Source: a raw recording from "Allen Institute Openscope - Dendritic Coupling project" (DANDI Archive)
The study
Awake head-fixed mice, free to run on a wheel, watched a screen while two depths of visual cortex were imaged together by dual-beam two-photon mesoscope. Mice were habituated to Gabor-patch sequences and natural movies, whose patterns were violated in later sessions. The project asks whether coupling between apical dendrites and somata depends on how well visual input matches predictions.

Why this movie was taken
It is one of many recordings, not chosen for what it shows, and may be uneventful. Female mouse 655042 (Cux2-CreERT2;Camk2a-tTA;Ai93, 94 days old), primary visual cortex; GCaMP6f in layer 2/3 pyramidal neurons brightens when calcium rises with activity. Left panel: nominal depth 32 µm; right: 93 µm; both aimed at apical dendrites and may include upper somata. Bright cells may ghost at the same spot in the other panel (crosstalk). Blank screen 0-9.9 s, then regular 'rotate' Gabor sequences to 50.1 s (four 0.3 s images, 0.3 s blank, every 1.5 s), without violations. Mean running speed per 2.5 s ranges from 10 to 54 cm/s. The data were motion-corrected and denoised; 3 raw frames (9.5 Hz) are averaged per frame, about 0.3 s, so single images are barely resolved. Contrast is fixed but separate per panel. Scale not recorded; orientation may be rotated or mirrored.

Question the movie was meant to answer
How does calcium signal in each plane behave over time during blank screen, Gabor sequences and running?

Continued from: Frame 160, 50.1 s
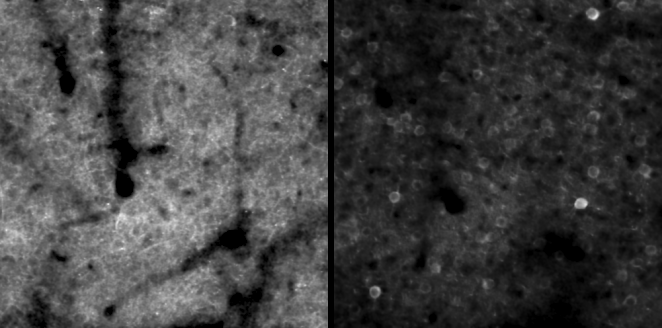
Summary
Layer 2/3 pyramidal neurons extend apical tufts toward the pial surface, where feedback and modulatory inputs arrive. Spikes and dendritic events admit calcium, which GCaMP6f reports. From 0 to about 36 s, through blank screen and then Gabor sequences, activity was sparse: single somata and processes flared for one to three seconds, mainly at 1.6-5 s and 24-27 s. No population change marked sequence onset at 9.9 s.

At 36.6-36.9 s both planes switched to shared volleys. Nine followed until 49.2 s, 1.5 s apart and peaking within about 0.3-0.4 s of nominal sequence onsets, tending to shrink. Surface tufts lit along whole branches, probably through backpropagating bursts or regenerative events, and the deeper neuropil pulsed in the same frames. Only about one in six deep somata clearly joined, with individual delays, and many outlasted the tufts. By 50.1 s the tufts were nearly back to baseline, while a few somata remained bright.

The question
The movie answers this partly. Both planes are sparse during the blank screen and through about 18 sequences (for example 31.5 s), so sequences alone do not drive the population. From 36.9 s surface and deeper neuropil pulse together near sequence onsets (36.9, 38.5, 40.0, 42.9 and 47.6 s), clearing by frames such as 43.8 s; deep somata are more selective and often slower to decay (39.1, 43.8 s). Running does not increase activity in any simple way here: quiet spells include running at 35-54 cm/s, while the early bursts, the 24-26 s cluster and the first volleys come at 10-22 cm/s, and later volleys persist at 28-38 cm/s. In other work, running raises visual responses in V1 (PMC5030095), and in this mouse four days later overall signal rose with speed, so 2.5 s averages from one episode settle nothing. Coupling remains unresolved.

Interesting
1. Sequence pacing appeared only late. The pacing is fairly secure; the cause is not. The somata most active before 36 s took little part, so a different ensemble was recruited. Its stimulus may have changed: in a related study mean orientation varied between sequences (PMC10860604), but the orientations here are not recorded. The focal plane also slid slightly, mostly between 33 and 36 s, and may have exposed other dendrites, though the same in-focus deep somata changed too. Align orientation, pupil, speed and depth, vary the interval, and return to blank to exclude an internal rhythm.

2. Two surface-deep pairs repeated: one deep soma with a branched surface process (2.8 and 24.6 s), and an offset deep profile with a compact surface spot (12.6 and 35.0 s). They lie too far apart sideways for crosstalk and may be somata with their own dendrites. I am moderately confident. Reconstruct these cells, then image each pair faster.

3. Fine branches dimmed before the compact core, probably one tuft's trunk or branch point, and before many somata. Slower clearance in thicker compartments is likely, but display saturation of the core and longer somatic firing would look similar. Combine faster, unsaturated imaging with spike recording and measured diameters.

